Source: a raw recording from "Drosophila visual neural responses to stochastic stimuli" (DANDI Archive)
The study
The authors image neurons of the motion-detection circuit in the optic lobe of living fruit flies viewing visual stimuli. They alter ion channel expression in single cell types to ask how the timing of excitatory and inhibitory inputs to the direction-selective T4 and T5 cells relates to the speed tuning of motion detection.

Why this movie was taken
It is one of many recordings made to compare responses of manipulated and control neurons; it was not chosen for what it shows. This female fly carries RNAi against the potassium channel slowpoke in Tm3, an excitatory medulla input to T4. The single panel shows two-photon fluorescence (930 nm excitation) of Tm3 axons with GCaMP6f, brighter when calcium rises. The clip covers 59.69 s in 195 frames, each averaging 4 raw frames (about 0.31 s per frame, using the stated 13 Hz; the series header says 3 Hz, taken to be an error). It is an excerpt (raw frames 5431-6210 of 11577). The stimulus during it and the scale are not recorded. Stripes or uniform background flicker are probably stray stimulus light. Frames appear already motion-corrected, so black margins and jumps can occur; one raw frame was moved back. Smoothing is 1 px, contrast is fixed, bleaching is uncorrected, and the view may be rotated or mirrored.

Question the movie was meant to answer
Does the fluorescence of Tm3 axons change over time during a visual stimulation session in this fly, and if so where, when and how uniformly?

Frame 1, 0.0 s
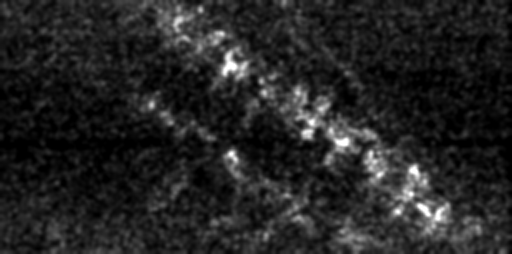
Tm3 neurons repeat column by column across the medulla, each sampling a small patch of visual space. In other work, light reduces glutamate release from L1 and Tm3 calcium rises; this needs glutamate-gated chloride channels and also GABA receptors, so the sign inversion is spread over several synapses (PMC6845231). Calcium entering Tm3 terminals triggers acetylcholine release onto T4 dendrites in medulla layer 10, one of the fast excitatory inputs T4 compares with delayed or inhibitory ones to detect direction. Slowpoke, a calcium- and voltage-gated potassium channel, should help repolarise the membrane. Knocking it down could prolong or reshape Tm3 responses and so alter T4's speed tuning, but without a control in this clip that effect cannot be judged here.

The main row of bright, irregular clumps is probably the layer of Tm3 terminals, with the clumps and darker gaps suggesting roughly one arbor per column. A fainter parallel row is probably another medulla stratum of the same cells, because faint thin processes, probably axon shafts, run between the two rows. At this moment GCaMP6f fluorescence is uneven, with compact bright patches, likely boutons, inside dimmer arbors. Bright patches may hold more calcium, more indicator or more membrane in the focal plane. One frame cannot separate resting signal from a response, so this is only a reference for later change.

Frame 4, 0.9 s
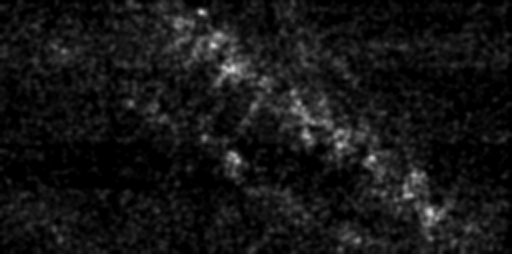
Calcium in the Tm3 terminals probably fell at the end of this interval. GCaMP6f stays bright in most arbors through 0.6 s, with only patchy flicker between boutons, then dims along the whole main row within one frame step (about 0.3 s). The brightest boutons toward one end of the row lose most, while the same arbors stay recognisable in place, which argues against a large sideways movement.

A drop this fast is compatible with calcium being pumped out or buffered and GCaMP6f unbinding it. Because neighbouring columns dim together, they may share a change in input, for example less L1 disinhibition after a light decrease, but the stimulus is unknown.

The tissue between arbors also darkens, so lost stray light could contribute; the bright boutons appear to fall further than this background, and a small focus shift remains possible. One dim frame does not settle it, nor does it show any slowpoke effect.

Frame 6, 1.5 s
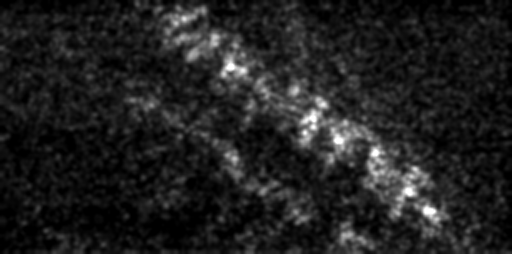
Calcium in the Tm3 terminals probably rises again across columns by 1.5 s, after staying low through 1.2 s. Above the local background, the main row gains about two thirds within one frame step and the parallel row brightens with it, while stray light between the arbors does not rise, so added light cannot explain the recovery.

The relative pattern of clumps is the same before, during and after the dip, within the graininess of single frames. The thin neurites and the stalked bouton that stand out at 1.2 s are therefore probably structures that are always present, seen when the terminals around them are dim. A shift of the layer through focus is not needed, which supports my reading of a calcium fall at 0.9 s.

The stray light is lowest at 0.9 s and partly back at 1.2 s, one step before the terminals recover. If stray light follows the display, this order fits a brief dimming followed by a light increase: L1 would inhibit Tm3 less, and calcium would build up over a few hundred milliseconds.

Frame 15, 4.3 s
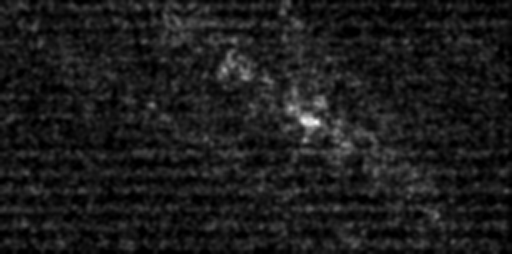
Tm3 columns now diverge: calcium probably rises in central terminals while it falls in their neighbours, then falls nearly everywhere. The whole row first dips by about a third at 2.8 s, just after the stray light has dimmed. At 3.4 s boutons in the central columns brighten, and by 3.7 s they are well above their usual level while arbors toward both ends fade, one end first. At 4.3 s one central bouton stands out above a dim row, and the parallel row has almost vanished.

The central clumps stay recognisable in place, which favours calcium, although tilt could still dim the ends. Fine, regular stray-light bands replace irregular zones from 2.8 s, before the central surge, so the display probably changed first. The light between the arbors is no lower afterwards, so a switch to darkness is unlikely. One guess is that the display became steady straight after a dim moment: a local light increase would excite central columns, while others gained little or were held down by surround inhibition, and all then lost drive as the light stayed constant. The effect of slowpoke knockdown on this decay remains untestable without a control.

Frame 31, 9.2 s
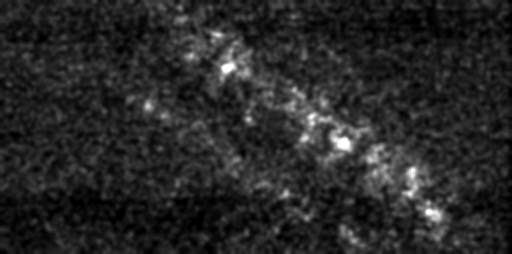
Calcium in the Tm3 terminals probably stays low for over three seconds, then rises across many columns together. The bouton that stood out at 4.3 s fades by 5.2 s, and arbors in both layers remain faint through 7.7 s. The main row partly recovers at 8.3 s and is bright along its length at 9.2 s, when the parallel row also returns.

Several arbors reappear where they were before, and the tissue between them brightens much less, which favours calcium entry over added stray light. A return of the layers to focus could still contribute. The brightest boutons now belong partly to different columns from the central one at 4.3 s, so the columns do not simply rescale together.

Probable stray-light banding changes from fine stripes to broad zones as recovery begins, hinting at a new stimulus phase. One guess is that a light increment depolarised many Tm3 cells through L1 disinhibition after a weakly driving period. Without stimulus timing or a control, the slow build-up cannot be attributed to slowpoke loss.

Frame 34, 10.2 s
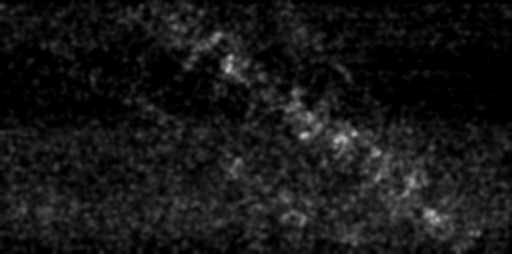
Calcium in the Tm3 terminals probably falls again across many columns, so the shared rise at 9.2 s was brief. Above the local background, the row loses about a sixth by 9.8 s and two fifths by 10.2 s, in all columns together. The parallel layer fades in step, leaving only patches.

The clumps keep their places and their relative brightness, so loss of focus is not needed to explain the fall. They dim even where the tissue around them stays lit, so lost stray light cannot be the whole cause. Decay over a few hundred milliseconds suits calcium clearance and GCaMP6f unbinding once depolarisation ends.

The stray light also steps down at 9.8 and 10.2 s, to less than half its level at 9.5 s. If it follows the display, Tm3 is losing drive as light decreases, perhaps because L1 inhibition returns. The stray light now changes from frame to frame in broad zones, unlike the regular fine bands of the low phase, so this active phase probably accompanies a fluctuating display.

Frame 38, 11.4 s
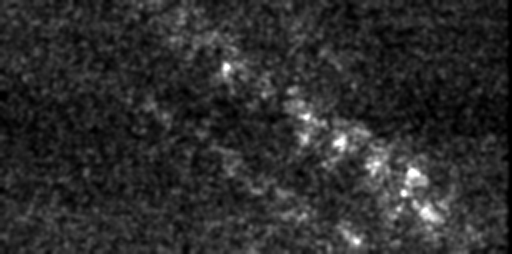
Tm3 terminals follow a rapidly changing drive, with calcium probably rising, falling and rising again between 10.5 and 11.4 s. The arbors are still dim at 10.5 s, brighten along the row at 10.8 s, fade at 11.1 s and return at 11.4 s, when one bouton in the parallel layer also stands out. The stray light halves at 11.1 s and more than doubles at 11.4 s, so calcium and probable display brightness change together, as expected of a cell excited by light increments.

The gain is uneven: columns toward one end rise above their usual level, while those toward the other end stay fainter, apart from one bright bouton. A stimulus that differs across visual space could explain this, with some columns receiving larger increments.

The arbors keep the same overall pattern through the dips, so movement through the focal plane is not needed. The thin process beside the row, perhaps an axon shaft, is clearest when the terminals are dim because it changes less than they do.

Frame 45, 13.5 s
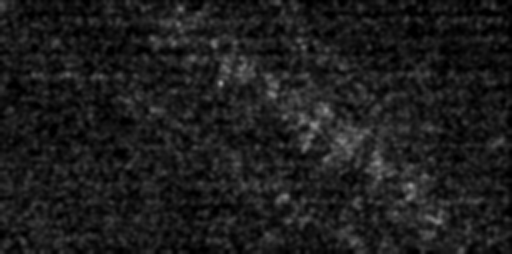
Calcium in the Tm3 terminals probably rises across nearly all columns by 12.9 s, then falls to about a third of that level over the next 0.6 s, giving the clearest shared fall so far. Before this, the row brightens at 11.7 s, including columns that were faint at 11.4 s, so that unevenness was brief. It dips at 12.0 s as the stray light drops sharply, then climbs to its highest level after a strong increase in stray light at 12.6 s.

From 12.9 to 13.5 s, the central arbors stay recognisable in place as they fade in two steps, and the parallel layer fades with them. Fading of the same arbors favours calcium clearance and GCaMP6f unbinding. Fine regular bands return at 12.9 s, as at the first shutdown, so the display probably stopped fluctuating just before the fall.

One guess is that L1 inhibition returned as light fell from its peak and then stayed steady, closing calcium channels in many terminals. The tissue between arbors darkens far less than the boutons by 13.5 s, so lost stray light cannot explain the fall. The decay says nothing about slowpoke without a control.

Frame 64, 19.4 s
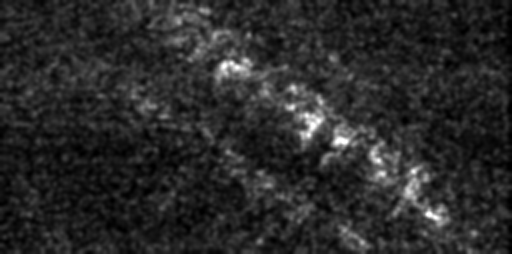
Calcium in the Tm3 terminals probably stays low for about four seconds, then rises in both layers within one second. The arbors remain faint through 17.8 s. They begin to recover at 18.2 s and more than double by 18.5 s, most strongly toward one end; by 19.4 s central arbors have caught up.

This repeats the earlier low phase and recovery at 8.0 s, about ten seconds apart, which favours a shared periodic drive over chance drift in depth. Fine regular stray-light bands fill the low phase and give way to broad, changing zones at 18.2 s, exactly as recovery begins. The stray light in the low phase is moderate and nearly constant, not darker on average than many active frames. The low phase is therefore probably a period of steady light, and the active phase one of fluctuating light.

That would suit Tm3, which in other work is a band-pass cell whose response to a light step decays back toward baseline (PMC7069908). Steady light would leave its terminals near rest, while repeated increments, relayed through reduced L1 inhibition, would keep reopening calcium channels. Slowpoke's contribution remains untestable.

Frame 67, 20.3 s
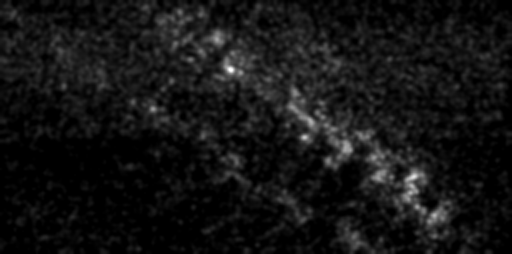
Calcium in the Tm3 terminals probably falls across columns at 20.3 s, after peaking near 19.7 s and slipping a little at 20.0 s. The whole row then dims in one further step, to about two thirds of its peak above the local background, and the parallel layer dims in proportion. The arbors stay traceable and keep their relative brightness, so the fall is shared by the columns and needs no movement in depth.

The surrounding tissue darkens sharply in the same frame, by about two thirds. Part of the raw dimming is this lost stray light, but the boutons also fall relative to it, leaving room for calcium clearance. If the display dimmed, L1 could have resumed inhibiting Tm3; the stimulus itself is not recorded.

A similar fall at 10.2 s also came with dimmer stray light, so these dips probably mark dark moments within a fluctuating active phase rather than the end of one.

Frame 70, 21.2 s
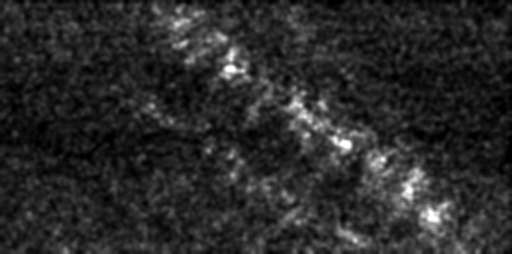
Calcium in the Tm3 terminals probably rises again across columns by 21.2 s, so the fall at 20.3 s was a short dip within an active phase, not the start of a new low phase. The arbors reach their minimum at 20.6 s, recover partly at 20.9 s, then develop compact, intense boutons along the whole row.

The stray light leads this sequence: it is lowest at 20.3 s and already rising at 20.6 s, one frame before the terminals begin to recover. Above the local background the row gains about three quarters from 20.6 to 21.2 s, which added stray light cannot explain. Renewed depolarisation opening calcium channels in many terminals would fit, probably through reduced L1 inhibition as the display brightens. The short lag suits synaptic delay plus calcium build-up and GCaMP6f binding.

The overall pattern of arbors stays within its usual frame-to-frame variation, so a return to focus is not needed. A similar dip and rebound occurred at 0.9 to 1.5 s, again with stray light leading.

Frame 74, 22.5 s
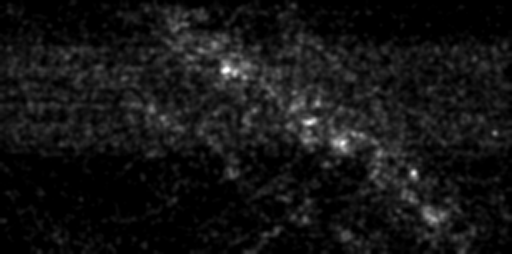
Calcium in the Tm3 terminals probably falls across columns by 22.5 s, after declining unevenly from 21.5 s. Boutons stay strong along the row at 21.5 s and soften in several columns at 21.8 s. At 22.2 s most arbors are still clear; by 22.5 s the row has lost about a third of its signal above the local background, and the parallel layer is patchy.

Stray light splits the last frame into lit and dark zones and falls overall by more than half, yet the central arbors dim even where the surrounding tissue remains lit, so lost light cannot explain all of it. Calcium clearance after L1 inhibition returns with a darker display would fit.

The timing is close to the fall that ended at 13.5 s, about nine seconds earlier, but the fine regular bands that accompanied both earlier low phases are absent and the terminals are still far above their low-phase level. This is more like the brief dips at 10.2 and 20.3 s than a shutdown. Individual arbors vary in outline between frames no more than elsewhere in the active phases.

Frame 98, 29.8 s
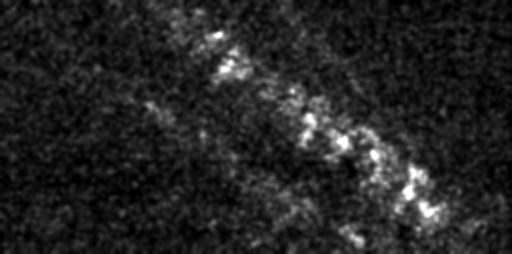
Calcium in the Tm3 terminals probably rebounds at 22.8 to 23.1 s, falls to a low level by 24.0 s, stays low for almost four seconds and then rises across nearly all columns, completing a third cycle. The fall at 22.5 s was therefore another brief dip; the true shutdown begins at 23.4 s, when fine regular stray-light bands are plain. The arbors are dim in both layers through 27.7 s. They begin to rise at 28.0 to 28.3 s, light up along the row at 28.6 s, dip at 29.2 s after a dim moment, and reach a strong, shared peak at 29.8 s.

Recoveries now begin near 8, 18 and 28 s, strong evidence for a shared periodic drive. Bands fill each low phase and vanish as recovery begins. Since the banded light is moderate and nearly constant, the display probably alternates steady and fluctuating light, not darkness and light. Fluctuation would repeatedly release Tm3 from L1 inhibition and reopen calcium channels.

The central arbors reappear in place while the tissue between them brightens little, favouring calcium over added light. Columns toward one end and the centre respond most strongly, so the rise is shared but uneven.

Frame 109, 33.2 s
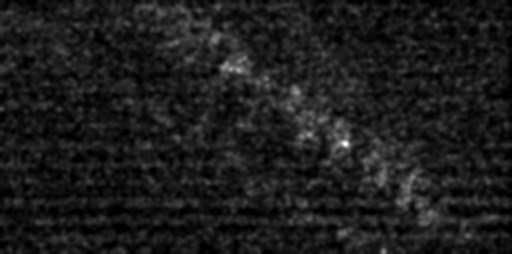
Calcium in the Tm3 terminals probably dips at 30.2 to 30.5 s, recovers by 31.1 s and stays high until 32.6 s, then falls across both layers within about 0.6 s. The dip removes over a third of the row's signal in nearly every column. Stray light drops at 30.2 s but is back by 30.5 s while the terminals are still low, so lost stray light cannot explain the dip; the order fits a brief dark moment followed by slower calcium recovery.

Earlier dips at 0.9, 10.2 and 20.3 s also coincided with dimmer stray light. Together they suggest that Tm3 tracks the brightness of a fluctuating display, with L1 inhibition returning in its dark moments. The arbors keep their relative brightness through the dip, so brain movement is not needed.

The fall at 33.2 s leaves faint arbors in place and one compact central bouton, rather as at 4.3 s. Fine regular bands return from 32.9 s, as the fall begins, so the display has probably become steady and a fourth low phase has begun. The active phase again lasted about five seconds.

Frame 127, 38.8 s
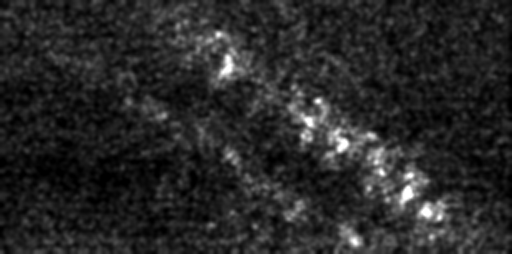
Calcium in the Tm3 terminals probably stays low for about four seconds, then rises in both layers in under a second, completing a fourth cycle. The compact central bouton at 33.2 s is gone by 34.2 s, as its remaining calcium probably cleared. The row then stays a faint trace through 37.8 s, begins to rise at 38.2 s and is nearly four times brighter above the local background by 38.8 s, strongest toward one end. A stretch between the central columns and the other end looks dim mainly because it holds few arbors, although it also rises slightly late.

This recovery comes where a roughly ten-second drive predicted it (near 8, 18, 28 and now 38 s), with no obvious weakening, so Tm3 does not appear to fatigue strongly. Stray light increases too, but far less than the terminals. Fine regular bands end at 38.2 s as calcium begins to rise, again pointing to a switch from steady to fluctuating light; repeated release from L1 inhibition at light increments is the likely, untested cause. The joint rise fits depolarisation spreading through each Tm3 cell, if both layers are Tm3 processes.

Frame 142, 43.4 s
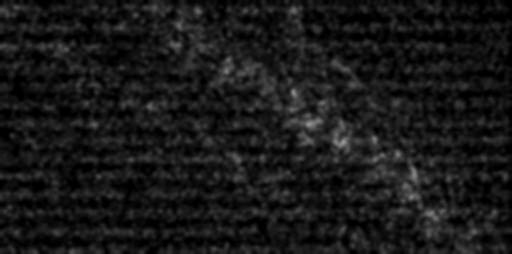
Calcium in the Tm3 terminals probably dips at 39.7 to 40.0 s, recovers by 40.6 s and stays high until 41.8 s, then falls in two stages into a fifth low phase. The dip removes about a fifth of the row's signal along its length, and the stray light is lowest at 40.0 s, as in earlier dips. By 40.6 s the sparse stretch between the centre and the far end has joined in fully.

From 42.2 to 42.5 s the arbors lose about a third of their signal while the surrounding tissue stays lit, so this fall is not lost light, nor does it follow an evident dimming; average brightness is thus an imperfect guide to Tm3's drive. They recover slightly at 42.8 s, then fall to the low level by 43.7 s. Fine regular bands appear at 43.1 s, as this last fall begins, so they again mark the switch to steady light. Calcium clearance after loss of drive would fit.

One stalked bouton near the strongly responding end stays bright at 42.5 s and then fades with the row; it may have held calcium longer or received stronger local input, and its persistence cannot be credited to slowpoke loss.

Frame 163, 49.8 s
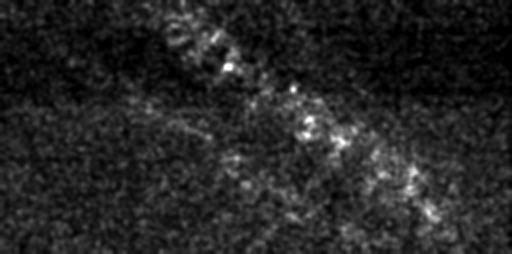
Calcium in the Tm3 terminals probably stays low for about four seconds, then rises unevenly in both layers, completing a fifth cycle on the roughly ten-second schedule. Arbors remain faint traces through 47.7 s. The fine bands end at 48.0 s and the row partly brightens by 48.3 to 48.6 s, sinks briefly at 48.9 s while the stray light is dim, and climbs again from 49.2 s. By 49.8 s compact, intense boutons stand out in the centre and toward both ends. In the parallel layer, a thin, straight neurite, probably an axon shaft or a connecting branch, becomes visible among patchy arbors.

Part of the last gain is added stray light, because much of the surrounding tissue brightens too. However, the terminals also gain above that background, and arbors near one end brighten where the tissue around them stays dark, which favours calcium entry.

Five similar recoveries suggest that Tm3's drive, probably repeated release from L1 inhibition as a steady display starts to fluctuate, returns without obvious adaptation. The stepwise build-up matches interruptions in the light, so it need not reflect slow calcium handling, and crediting it to slowpoke loss would need a control.

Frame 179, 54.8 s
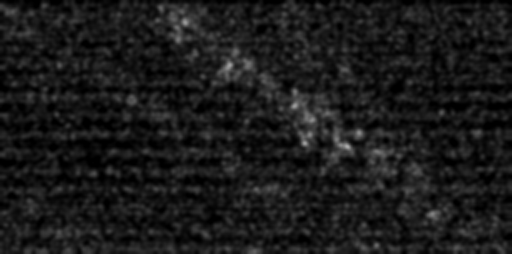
Calcium in the Tm3 terminals probably stays high until about 52.3 s, dips across the row at 52.6 s, surges in central columns by 53.2 s, then clears by 54.8 s, starting a sixth low phase on schedule. At 53.5 s the central columns reach almost twice their usual active level while both ends stay below theirs. At 53.8 s the central boutons remain intense, in the same shapes and places, as arbors toward both ends fade, most at the far end.

Central boutons of the parallel layer surge and outlast their neighbours in the same way. This matching pattern favours local calcium entry into both layers of the same Tm3 cells over stray light, though tilt could contribute.

A similar surge in the same columns came before the fall at 4.3 s, five cycles earlier. Both times the stray light had been dim just before fine regular bands began (2.8 and 52.9 s), and the surge followed the bands. One guess is that the steady light arrived as an increment or edge for these columns, giving a brief ON response before Tm3 settled. Why neighbours did not share it is unknown; surround inhibition is possible. Slow central decay cannot be credited to slowpoke loss.

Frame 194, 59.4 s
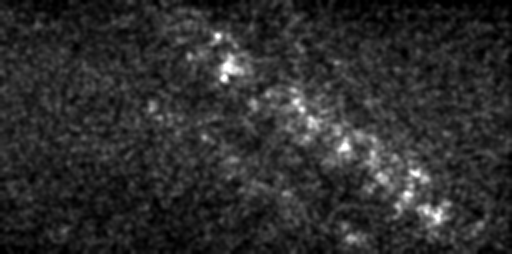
Calcium in the Tm3 terminals probably clears further, stays low for about three seconds, then starts rising across the row between 57.8 and 58.5 s, completing a sixth cycle on the roughly ten-second schedule. One central bouton holds its place as a faint spot at 57.2 and 57.8 s, then brightens strongly by 59.4 s, which favours calcium entry over refocusing. At 58.5 s, boutons toward one end light up where the nearby tissue is dark, so stray light cannot explain their rise. Above the local background, the row is about three times its low level by 59.1 to 59.4 s. Fine regular bands give way to broad zones at 58.2 s as the rise begins.

Over the clip, Tm3 calcium changes repeatedly and together across columns and in both layers, but unevenly, with no obvious adaptation. It is low when the stray light is steady and high when it fluctuates. Repeated release from L1 inhibition at light increments is the likely drive, but it remains untested here, as does any effect of slowpoke loss.

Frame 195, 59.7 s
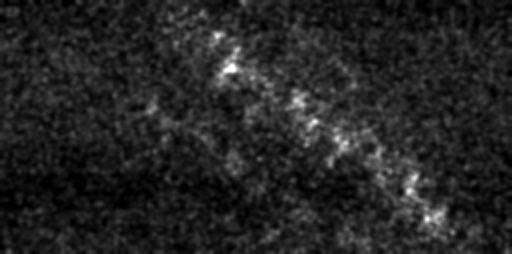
Tm3 terminals remain in the active phase of the sixth cycle, with calcium still raised: the main row stays bright along its length, although it loses about a sixth of its signal above the local background. This softening is no larger than earlier flicker within active phases, and the stray light dims in the same frame, so a small fall in drive as the display darkens is possible but not established.

Several details seem redrawn: a compact bouton near the centre gives way to a branched group, the curved neurite beside the row disappears, and a thin process now links patches in the parallel layer. The overall pattern of arbors is nevertheless as close to the usual one as in other active frames, so these differences are probably graininess in single frames and need no movement in depth.

This warns against reading a single bouton in one frame as calcium, as I did at 59.4 s; the shared, repeated rises across many columns remain the stronger evidence.

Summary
Tm3 neurons carry light-increment signals column by column through the medulla. In other work, light lowers L1's glutamate release and Tm3 calcium rises, through glutamate-gated chloride channels and GABA receptors at several synapses (PMC6845231). Calcium in Tm3 terminals drives acetylcholine release onto T4. Slowpoke should help repolarise Tm3.

In this fly, calcium in the main row of Tm3 terminals and in the fainter parallel layer, probably another medulla stratum of the same cells, alternates between about five seconds high and four to five seconds low. Low phases fill roughly 4.6-7.7, 13.5-17.8, 24.0-27.7, 33.5-37.8, 43.7-47.7 and 55-57.8 s. Recoveries begin near 8, 18, 28, 38, 48 and 58 s. Short dips interrupt every complete active phase, for example near 0.9, 10.2, 20.6, 22.5, 30.5, 40.0 and 52.6 s.

Stray light suggests why. In low phases it is moderate and nearly constant; in active phases it has a similar mean but swings several times more widely. Fluctuating light probably drives Tm3, while steady light lets its calcium clear. Arbors hold their places and relative brightness through almost all dips and recoveries, so movement in depth is not needed, though single-bouton detail in one frame is grainy.

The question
The movie answers largely yes. Fluorescence changes over time in both layers and every column, on a roughly ten-second cycle. Above background, the main row is about three times brighter in active than in low phases, and the low level stays the same through the clip, with no obvious bleaching or fatigue. The clearest falls are at 12.9-13.5, 32.6-33.5 and 53.5-54.8 s, and the clearest recoveries at 18.2-18.5 and 38.2-38.8 s. The response is shared but uneven: columns gain from about twofold at one end to over fourfold toward the other, and central columns outlast their neighbours near 3.7 and 53.5 s. The stimulus is inferred from stray light, not recorded. A control fly from the same dataset shows a similar ten-second cycle, so the cycle is not made by slowpoke knockdown; differing fields and brightness prevent any comparison of response size or speed.

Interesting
1. Tm3 stays active for five seconds of probable flicker but returns to a low level in steady light of similar average brightness. This fits a band-pass cell whose response to a light step decays (PMC7069908). Confidence is moderate, because the display is inferred. Aligning the stimulus record with these traces would test it.

2. Within active phases, calcium rises and falls with stray-light brightness in the same and the preceding 0.3 s frame, more closely than in time-shifted comparisons. Most dips, though not that at 42.5 s, come with or just after a dim moment. Confidence is moderate that Tm3 is following the display. Faster imaging with the stimulus record would give each fly's response delay and decay, the features slowpoke loss might alter.

3. The same central columns surge near 3.5 and 53.5 s, just after the light becomes steady following a dim moment, with both layers sharing the pattern at 53.5 s. A local light increment with surround inhibition of neighbours could explain this. Confidence is high that the surge recurs, low for its cause. Receptive-field mapping, followed by small and large light increments, would test it.

